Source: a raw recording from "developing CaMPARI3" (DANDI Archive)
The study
CaMPARI is a fluorescent calcium sensor that violet light converts permanently from green to red while calcium is high. Its fluorescence also dims reversibly on binding calcium, the opposite sign to GCaMP. To develop CaMPARI3, the authors expressed CaMPARI1 and candidate variants in mice with viral vectors and compared them by two-photon imaging of the living visual cortex.

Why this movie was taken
It is one of many such recordings made to compare variants. It shows CaMPARI1 variant 11 in mouse phpV11-4 (P60), delivered by retro-orbital injection of a PHP.N-capsid virus, imaged at 950 nm, 60 µm deep by the recording's name. It was recorded during visual stimulation, but stimulus type and timing are not stored. Left: fluorescence; active neurons should darken. Right: the same area, with the fall below each pixel's 85th percentile in this clip, in noise units, shown as white. The clip is 59.6 s, 150 frames, 0.4 s apart, each averaging 12 raw frames. It is a 172×172 px crop, enlarged twofold; scale not recorded. Crop and excerpt were placed using the authors' traces, not at random. Both panels are smoothed. Motion and bleaching are uncorrected, so these, stray light, vessel shadows or noise mottle can also appear on the right.

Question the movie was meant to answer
Does this variant's fluorescence change in the cortex during the recording, and if so where, when and how locally?

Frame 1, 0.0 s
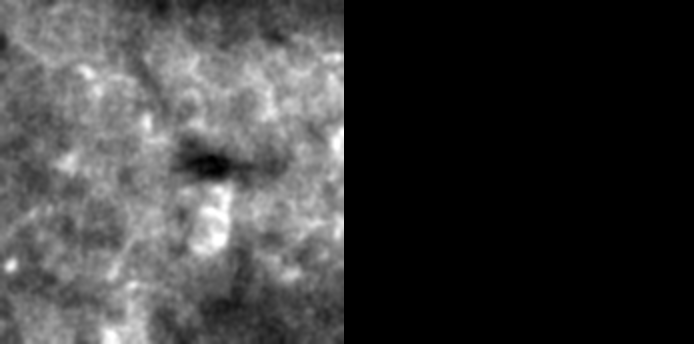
The tissue is the superficial visual cortex of a living mouse. At about 60 µm, this is probably layer 1, where the apical dendrites of deeper pyramidal cells meet incoming axons among sparse interneurons and glia. Many cells seem to carry the sensor after systemic viral delivery, since signal fills the felt of fine processes (neuropil). A few faint rings look like cell bodies with dimmer nuclei, and one compact, strongly fluorescent body, probably one or two highly expressing somata, stands out. The elongated dark gap beside it is probably a blood vessel, which holds no sensor, although the frame alone cannot prove that.

When neurons fire, voltage-gated channels, and NMDA receptors at active synapses, let calcium in. Calcium binds the sensor's calmodulin, which grips its peptide partner and dims the fluorophore; pumps and exchangers then clear the calcium and fluorescence recovers. The experiment asks whether this variant reports such activity during visual stimulation, in single cells or across shared neuropil.

For now, the dimming map is empty, so no region is detectably below its own bright reference level. That fits a low-calcium baseline, but does not establish silence: uncorrected bleaching would also make early frames brightest, and strong expression is not itself activity.

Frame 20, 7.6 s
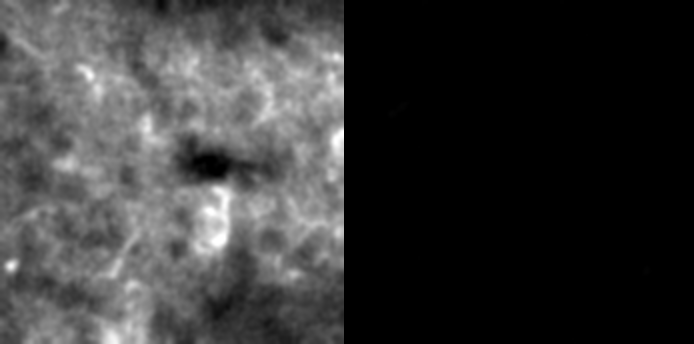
The cortex dims together and partly recovers once in these first seconds. From about 2.4 s the whole neuropil darkens, reaching about 5% below its starting level at 4.0 s, then brightens again by 5.6 s. The strongly expressing cell falls with it by about 3%. A shared calcium load in many dendrites and axons could do this, with CaMPARI dimming in each and recovering as pumps clear the ion. The image also blurs briefly at about 2.8 s, so a small movement of the brain accompanies the onset and may contribute.

The dimming map hardly shows this dip, only faint, scattered patches near 4 s, because it registers falls below a bright reference and the early tissue still lies above it. Its emptiness therefore does not mean a quiet cortex.

Recovery is incomplete: by 7.6 s the field is still about 4% below its start, in the neuropil and in the strongly expressing cell alike. Bleaching, or fluorophores slipping into a dark state under the laser, is the simplest reason, although a lasting rise in calcium could look the same.

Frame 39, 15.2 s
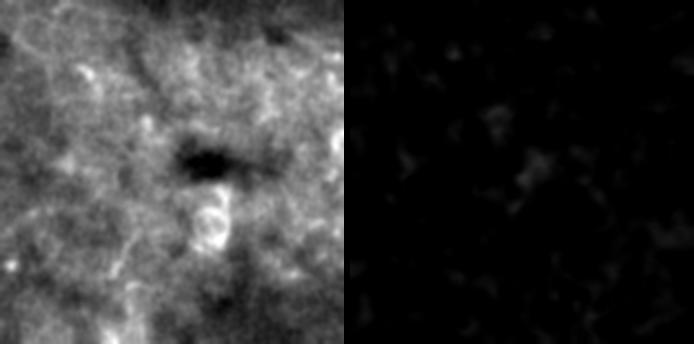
The cortex dims across the field again. Fluorescence falls by about 5% between 8.8 and 10.4 s, pauses, reaches its lowest at 12.8 s and has risen again by 15.2 s. This dip is visible on the map, as faint mottling almost everywhere. The strongly expressing cell falls in step by about 3%, so it is not spared. Shared synaptic input could do this: many dendrites and axons would take in a little calcium together, dim their CaMPARI, then recover as pumps clear it. Without stimulus times, a visual response remains a guess; a change in light reaching the tissue, for instance through dilating surface vessels, could look the same.

One round profile beyond the presumed vessel darkens about 6–8% more than the field at 10.4–11.6 s and stays below it to about 13 s. It could be a cell body or a knot of dendrites loading calcium, but it is only slightly larger than the strongest chance fluctuations.

The recovery shows that the dip is reversible, yet it stops about 3% short of the level at 8.8 s, so a slow loss of fluorescence continues. The last patch, at 15.2 s, lies on the edge of the presumed vessel, in tissue that was relatively brighter in the first seconds.

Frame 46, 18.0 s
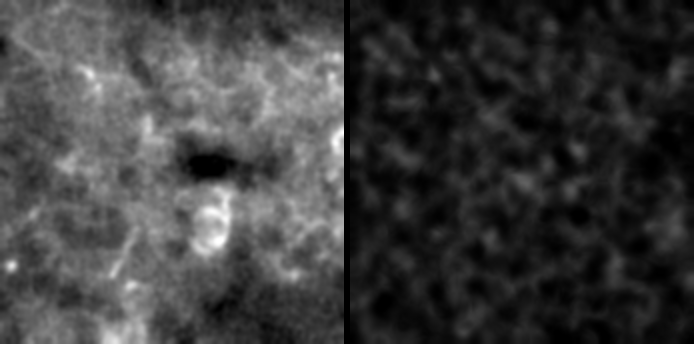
The neuropil is dimming across the whole field, which suits a shared process better than one neuron firing. Fluorescence falls in two steps, to 16.4 s and again after 17.2 s, and at 18.0 s is about 4% below its level at 15.2 s without yet reversing. Probably many axons and dendrites are loading a little calcium together, so CaMPARI in each dims slightly. A repeat after the earlier recoveries is what periodic visual drive might produce, but spontaneous network activity, arousal or less light reaching the tissue could also do it.

The strongly expressing cell dims with the field, by a similar 3–4%. It looks dark on the map only because that panel is scaled by each spot's own noise, so its darkness there does not mean it sits out.

The brightest patches border the presumed vessel. Relative to the field, that tissue was about 4–5% brighter in the first seconds and has since settled to its usual share, so the patches mark that slow loss and not a new local response.

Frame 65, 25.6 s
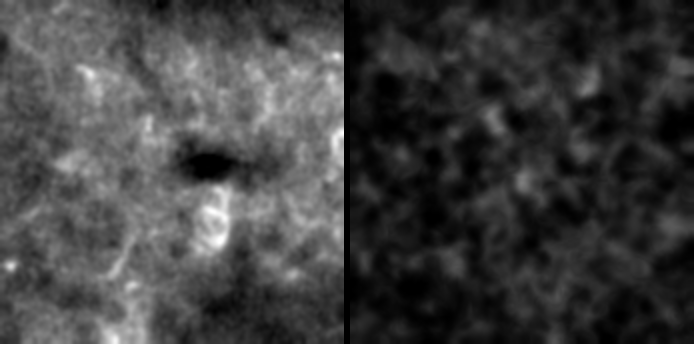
The neuropil does not hold one steady level. It reaches a low at 19.2 s, brightens slightly to 20.4 s, reaches a deeper low at 22.0 s, recovers to 24.8 s and is falling again by 25.6 s. These swings are small, about 1–3%, and irregular, which weakens my earlier suggestion of periodic visual drive. Small bursts of shared synaptic calcium could do it, but so could changes in blood volume over the tissue: in other mice, two-photon GFP signals, which do not report calcium, also fluctuate as vessels dilate and constrict (PMC12119086). Image sharpness does not follow the swings, so a focal shift is a poor explanation for them.

The strongly expressing cell falls with the field at 19.2 s and again at 25.6 s, so it is not silent on its own account; it shows nothing separate from its surroundings.

The best recovery here, at 24.8 s, is still about 3% below that at 15.2 s, so a slow loss of fluorophore probably underlies the dips and makes the map more mottled as time passes. The persistent patch against the presumed vessel belongs to tissue that has lost more than the field since the start, and the gap itself keeps its width.

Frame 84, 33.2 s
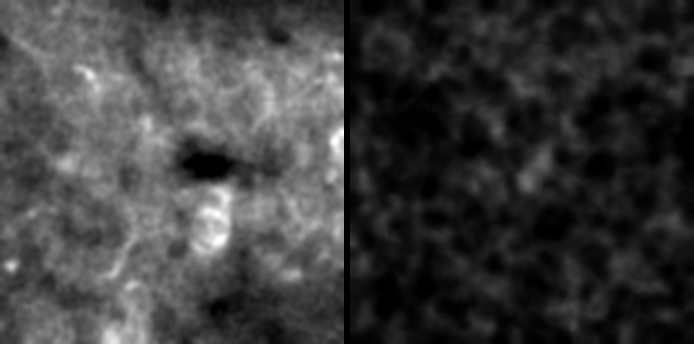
The neuropil dims together once more, then holds a plateau. Fluorescence reaches its low at 26.4 s, about 3% below the level at 24.8 s, recovers with a shoulder near 28.4 s, and from 30 to 33 s varies by less than 1%. A brief calcium load shared by many axons and dendrites, then pumped out, would fit, but so would a passing change in the light reaching the tissue.

The strongly expressing cell dips clearly at 26.4 s, by about 3.5%, slightly more than the field, and recovers within about a second. It therefore takes part in this event; whether through its own calcium or a shared optical change cannot be told.

The plateau equals the level at 24.8 s, so the slow loss has almost paused, yet it is still about 4% below the map's bright reference. The recovered cortex therefore keeps some mottling. The streak along the presumed vessel at 27.2 and 33.2 s is 3–5% darker than its surroundings, in tissue that was relatively brighter at the start. The gap keeps its width, so I see no vessel dilation, and a local response there is unsupported.

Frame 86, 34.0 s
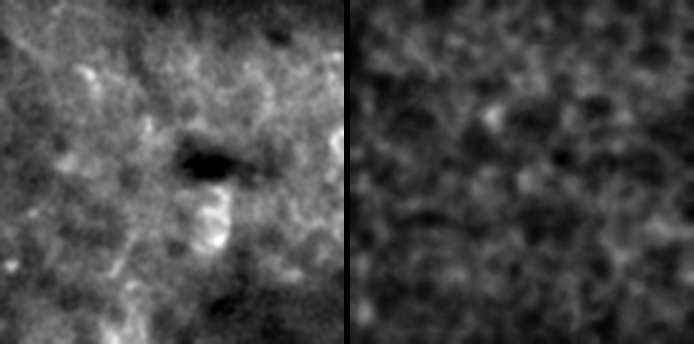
The neuropil is dimming together again, and quickly: fluorescence falls by about 3% between 33.2 and 34.0 s, over nearly the whole field, and has not yet reversed. Calcium entering many axons and dendrites at once could cause this. The strongly expressing cell falls by about the same fraction, so the event does not single out the neuropil; a drop in the light delivered or collected would treat both alike. The core of the presumed vessel stays dark on the map, but it has little signal to lose, so that does not separate the explanations.

The strongest new spot lies on a bright process near the vessel. Once the field-wide fall is discounted it is only about 2–3% below its usual share, within the ordinary fluctuation of this tissue, so I would not call it an active neurite. The streak at the vessel's edge becomes less distinct as the field dims around it, because most of its contrast is a standing difference and not part of this event.

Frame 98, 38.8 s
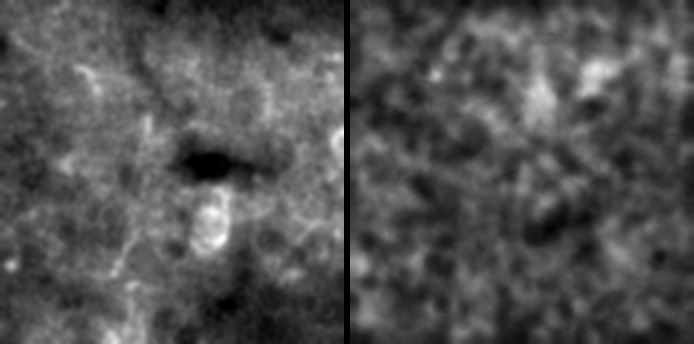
The neuropil stays low until about 35.6 s, partly recovers by 37.2 s, and then dims again, by about 3% at 38.8 s and not yet reversing. Renewed calcium entry into many dendrites and axons could do this, with CaMPARI brightening in between as calcium is cleared. The strongly expressing cell follows the same fall and rise.

Two patches beyond the vessel behave differently from each other. The one nearer the vessel stays at the field's level until 38.0 s, then drops suddenly: by 38.8 s it is about 7% darker than its surroundings. It covers a small ring with a dim centre, probably a cell body with its nucleus, whose bright rim is fading. Such a fast, compact fall is what a neuron filling with calcium should give, and it is the first local signal here that clearly exceeds the background fluctuation.

The farther patch is already 3–4% low at 37.2 s and hardly changes relative to the field afterwards. It lies in tissue that was relatively brighter in the first seconds, so slow loss explains it better than activity. The vessel gap also carries some mottling, as a change in light shared by the whole field would give.

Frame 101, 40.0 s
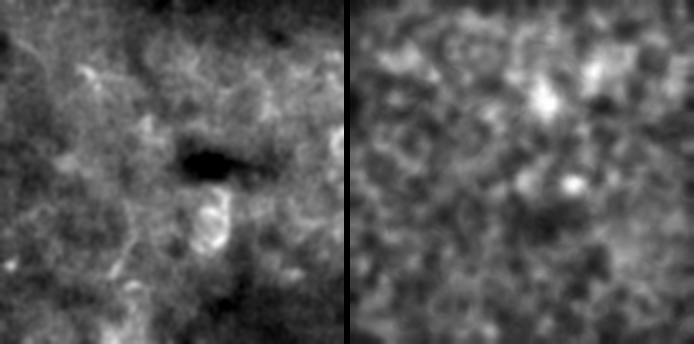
A single small structure beyond the vessel is probably filling with calcium. The ring nearer the vessel loses its bright rim and turns into a dark spot, reaching about 10% below its surroundings, or 13% below its own level two seconds earlier, at 39.2–39.6 s, and it begins to recover at 40.0 s. Its size and ring shape suggest a cell body with a dimmer nucleus, so a neuron firing a burst is the likeliest source. The bright process and the band of neuropil beside it keep their place and shape, and the field hardly moves sideways, which argues against simple displacement; a very local change in depth is not excluded.

The surrounding neuropil reaches its own low at 39.6 s, about 5% below the level at 37.2 s, and the strongly expressing cell falls by about 3%. The ring's response therefore sits on top of a field-wide dip.

The farther patch is only about 4% below the field and does not grow. A third spot emerges at 39.6–40.0 s where the tip of the strongly expressing cell meets the vessel, about 6% below the field. It may be a local calcium signal, but it lies on a steep edge, where a slight shift would also darken it.

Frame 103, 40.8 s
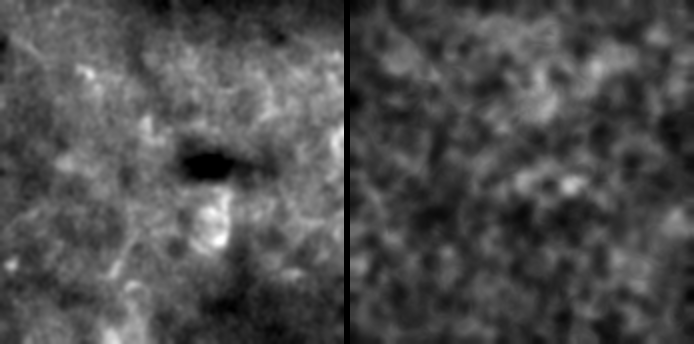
The small ring beyond the vessel is recovering, as a cell would while it pumps out calcium and CaMPARI releases it. From about 8–9% below its surroundings at 40.0 s it has risen to about 5% below at 40.8 s, half of its peak fall. The reversal rules out permanent loss of sensor there. It still exceeds the field-wide change, so it is not simply following the field.

The neuropil recovers at the same time, by about 2% over these 0.8 s. Many axons and dendrites could be clearing calcium together, but a shared optical change reversing would look alike. The farther patch fades with it and shows nothing of its own.

The spot at the tip of the strongly expressing cell behaves a little differently: it is darkest at 40.0–40.4 s, later than the ring, and is still about 5% below the field at 40.8 s. That delay could mean a separate small calcium signal, in a process of the cell or its neighbour, but the steep edge there keeps a local movement possible. The cell's body brightens only slightly, with no separate response.

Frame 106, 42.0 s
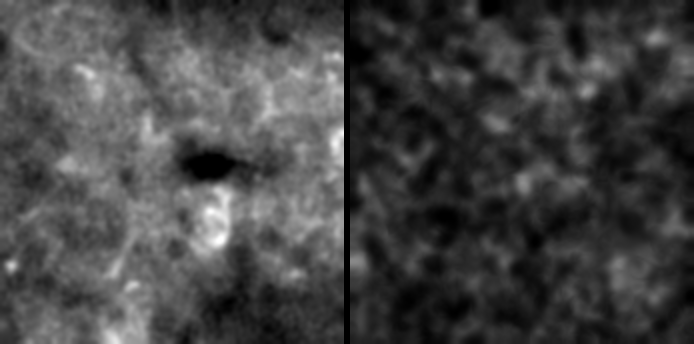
The small ring beyond the vessel returns almost to the field's level: it is about 3% below at 41.2 s and 2% below by 41.6–42.0 s, and its bright rim is visible again around the dim centre. The whole transient, a fall over about 1.2 s and a recovery over about 2 s, has the shape of a burst of calcium that is then cleared. Half the recovery took about 1.2 s. Purified CaMPARI1 releases calcium at 0.29 per second, a half-time of about 2.4 s (PMC6202339), so if this is calcium the variant unbinds faster in the living cell, or part of the fall has another cause.

The neuropil also keeps brightening, and by 42.0 s has regained about four-fifths of what it lost after 37.2 s. The shared recovery is as fast as the ring's, which could mean a common calcium decline or a reversing optical change.

The spot at the tip of the strongly expressing cell fades to about 2–3% below the field, within its usual fluctuation, so it too was transient. That cell's body recovers only modestly and adds no response of its own.

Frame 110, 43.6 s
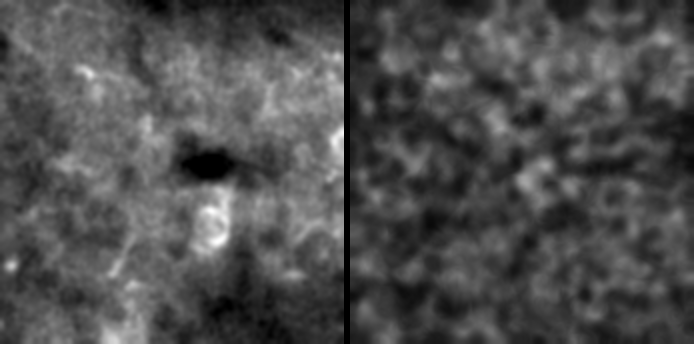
The neuropil ends its recovery at 42.4 s and dims together again, by about 2% at 43.6 s, not yet reversing. A new shared calcium load in many axons and dendrites would do this within about a second, but so would a small change in the light reaching the tissue. The recovered level at 42.4 s is about 6% below the map's bright reference, so mottling never clears, and slow loss of fluorescence accounts for much of it. The strongly expressing cell follows the field weakly.

The small ring beyond the vessel is back at the field's level by 43.2 s and does not respond again. Whatever activated it before does not recur with this field-wide dip, which supports the view that the two have different causes.

Spots around the presumed vessel's edge stand out on the map, but relative to the field this tissue is within about 2% of its usual level. They mark tissue that lost more fluorescence early in the recording. The gap keeps its width, so there is no sign of a dilating vessel.

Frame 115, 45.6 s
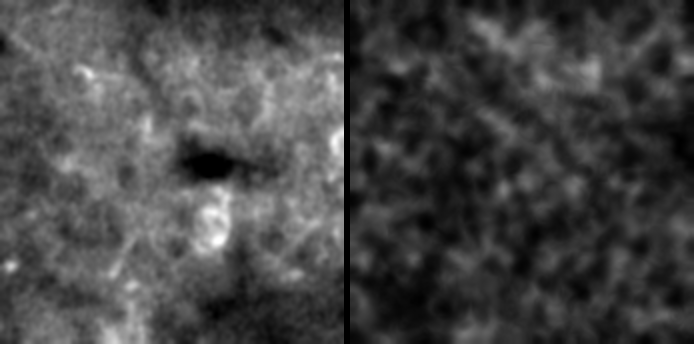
The neuropil dims slightly further to 44.0 s, then recovers over about a second and a half, by about 2% at 45.6 s. Calcium leaving many axons and dendrites together could do this at a plausible pace, but the reversal of a small change in brightness would look the same. The strongly expressing cell dips and recovers with the field, by about 2–3%, with no separate rise in calcium.

The spots at the vessel's edge and along its thin extension weaken as the field recovers. Once the field-wide change is discounted they vary by only 1–2%, and the gap's width does not change, so I see neither a moving vessel wall nor an active neurite there.

The farther neuropil patch beyond the vessel looks distinct at 44.8 s, but it is only about 3% below the field, within its normal fluctuation, and it was already relatively dim for many seconds. The small ring that responded earlier stays at the field's level, its bright rim intact. No local calcium signal is established in this interval.

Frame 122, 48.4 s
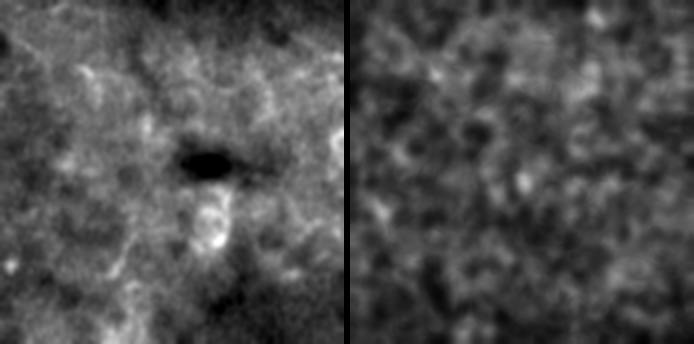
The neuropil completes its recovery at 47.2 s, then dims together again, by about 3% at 48.4 s and not yet reversing. Renewed calcium entry into many axons and dendrites could do this within about a second, as could a small field-wide change in brightness. Even at 47.2 s, the best level since 33 s, the tissue is about 5% below the map's bright reference, so the dip rides on a slow, lasting loss.

The strongly expressing cell falls with the field. The farther patch beyond the vessel regrows on the map as the field dims, but stays within 2% of its usual share. Its return to the same place reflects a standing difference in that tissue, not repeated activity.

A patch of neuropil well to one side of the cell darkens about 4–5% more than the field at 48.0–48.4 s. A cluster of active dendrites could do this, though it barely exceeds the local noise. The spot at the vessel's edge is within 2% of its usual level, and the gap has not widened.

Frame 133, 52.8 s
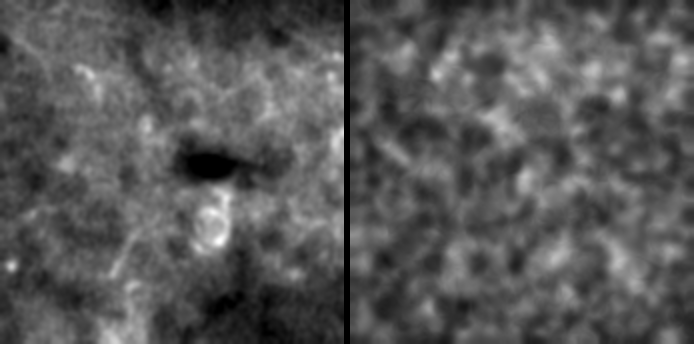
The neuropil now stays dimmed for longer: fluorescence reaches a low at 49.6 s, recovers only partly by 50.8 s, then sinks to an equal low at 52.8 s, about 5% below the level at 47.2 s. Overlapping calcium loads in many axons and dendrites could do this, but so could a longer change in the light reaching the tissue. The two lows match the trough at 39.6 s, so the long dip is not deeper than that one; its poor recovery in between partly reflects the slow loss that has lowered the baseline throughout.

The strongly expressing cell hardly takes part at 49.6 s, falling by about half as much as the field, but dims further with the second low, at its lower end too, by 52.8 s. This may be a small delayed response of its own, or a slight change of focus.

The farther neuropil patch stands out most at 50.4 s, some 3–4% below the field, then fades. The spot at the vessel's edge is about 3% low at 48.8–49.2 s and near its usual level afterwards. Both are close to noise.

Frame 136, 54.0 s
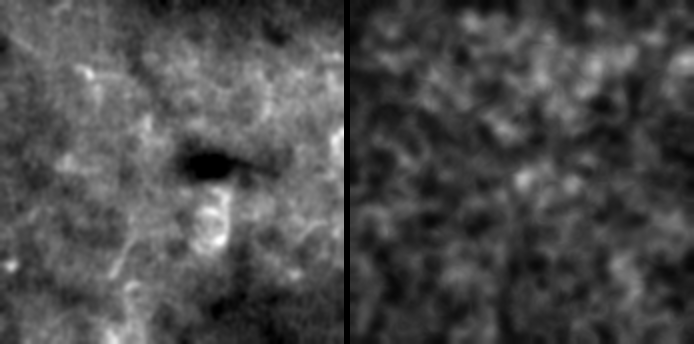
The neuropil recovers from its longer dip, as if many axons and dendrites were clearing calcium together: fluorescence rises by about 2% from 52.8 to 54.0 s. The rise is shared. The neuropil beyond the vessel keeps more mottling on the map, but its fluorescence recovers within half a percent of the rest, so I see no longer calcium load there.

The strongly expressing cell bottoms out at about 53.2 s, slightly after the field, and then brightens with it. A cell-wide calcium signal of its own could lag like this, but the difference is a single time step and its ring also blurs, so focus is as likely.

The elongated patch to one side of that cell, and the spots at its tip and the vessel's edge, are each only about 2–3% below the field apart from a brief 4% dip at the tip at 53.6 s. They fall within the ordinary fluctuation of small regions and give no firm sign of an active process. The reversal shows that the latest dip was not bleaching, although the level regained remains below that before it.

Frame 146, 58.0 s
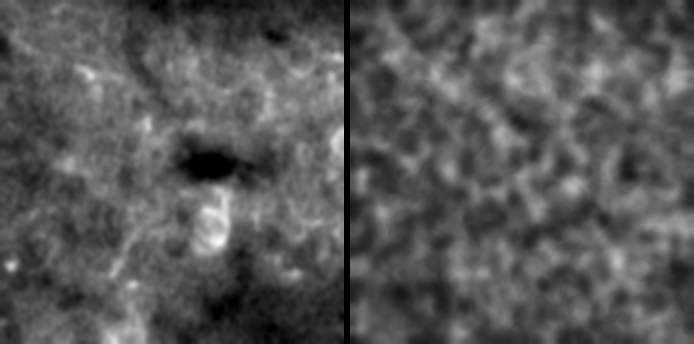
The neuropil recovers in two small steps and then dims together again. It peaks at 54.4 s, dips by about 1% at 55.2 s, and regains its best level at 56.4–56.8 s before falling by about 3% at 58.0 s, not yet reversing. Many axons and dendrites loading calcium within about a second could do this; a change in the light reaching the tissue remains as plausible. The best level is still about 7% below the map's bright reference and nearly 2% below that at 47.2 s, so the slow loss continues under the reversible dips.

The strongly expressing cell dims with the field, by about 2% against 4% when measured from the flanking high levels, so it shows no clear rise of its own. The vessel's core stays dark on the map because it has little signal to lose.

The patch beside that cell and the spots at the vessel's edge and the cell's tip shift in strength on the map, but differ from the field by no more than about 3%. The rod-like process fades and a curved one near it shrinks to a dot, so a small focal change may add to such local differences.

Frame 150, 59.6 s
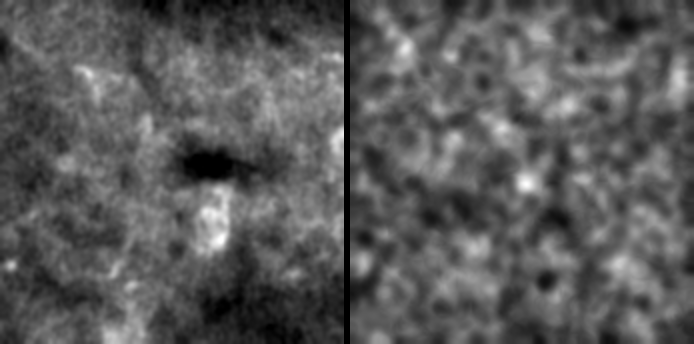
The neuropil ends the recording dimmed: it is low at 58.4 s, eases by less than half a percent through 59.2 s and falls again at 59.6 s. Calcium may still be raised in many axons and dendrites, though less averaging at the clip's end raises noise and probably explains the stronger contrast of the mottle. The field now stands about 15% below its first seconds, mainly through gradual loss, most likely bleaching or a dark state of the fluorophore.

A compact spot beside the presumed vessel, on its border with the strongly expressing cell, strengthens to 59.6 s on the map. It is only about 2–3% below its usual share of the field, in tissue that lost more than average early on, so an active neurite is not supported. The cell itself brightens slightly as its ring blurs.

Overall, this variant's fluorescence falls and recovers repeatedly across the whole field within seconds, and once, near 39–40 s, clearly in one small ring that is probably a cell body. The local event is the best candidate for neuronal calcium; no visually driven response is established.

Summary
In superficial visual cortex, probably layer 1, axons, dendrites and some cell bodies carry CaMPARI1 variant 11. Calcium entering during activity binds the sensor's calmodulin and dims it; pumps and exchangers clear calcium, and fluorescence recovers.

Three changes overlap. First, the whole field loses about 14% over the minute, fastest in the first 20 s. This is most likely bleaching or a dark state of the fluorophore, and it explains why the map is almost blank before 9 s and never clears after about 16 s. Second, the field repeatedly dims together by about 1–5% and recovers within seconds, with lows near 4, 10–13, 19–22, 26, 34–36, 39.6, 44, 49.6, 52.8 and 58 s. The early dip at 4 s is among the largest, though the map hardly shows it. The strongly expressing cell takes part in most of these dips, on average by somewhat less than the field. Third, one small ring beyond the presumed vessel, probably a cell body, darkens sharply at 38.4–42 s, to about 10% below its surroundings.

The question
Yes, at two scales, of which the local one is the better evidence for calcium. The ring beyond the vessel falls over about 1.2 s from 38.4 s, is darkest at 39.2–39.6 s, is half recovered at 40.8 s and nearly back by 42.0 s. It is the largest local change in the clip, its neighbours keep their place and shape, and the field moves sideways by a tiny fraction of a cell; a local change in depth cannot be fully excluded. In sister recordings of this variant, single ring-shaped cell bodies dim alone in the same way. Weaker candidates are a round profile at 10.4–13 s and the strongly expressing cell's tip at 40.0–40.8 s.

The field-wide dips are reversible and do not follow image sharpness, so neither bleaching nor focus explains them well. They are nearly proportional to local brightness, as expected from calcium shared throughout the neuropil but equally from less light reaching the tissue. Calcium-insensitive GFP also fluctuates under two-photon imaging as vessels dilate, and falls during drifting gratings (PMC12119086). Without stimulus times, no visual response can be assigned.

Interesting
1. One ring-shaped profile dims alone, by about 13% of its level two seconds earlier. This is probably a neuron firing a burst; confidence is moderate. Half-recovery takes about 1.2 s, faster than the roughly 2.4 s expected from purified CaMPARI1's calcium release (0.29 per second, PMC6202339). Test it by imaging several depths at once and repeating stimuli with known times, beside a cell-attached recording.

2. The field dims repeatedly and irregularly. Shared synaptic calcium, arousal and blood absorbing light are all possible; confidence in calcium is low. Record pupil, running and vessel diameter, co-express a calcium-insensitive red protein, repeat in mice expressing GFP alone, and test whether tetrodotoxin abolishes the dips.

3. Spots along the presumed vessel's edge mostly mark tissue that was 4–5% brighter than its later share of the field during the first 14 s or so. The gap keeps its width, so vessel dilation is not seen. A slow settling of the tissue or uneven bleaching is likely; I am moderately confident. Let the preparation settle under the laser before recording, and label plasma with dextran.

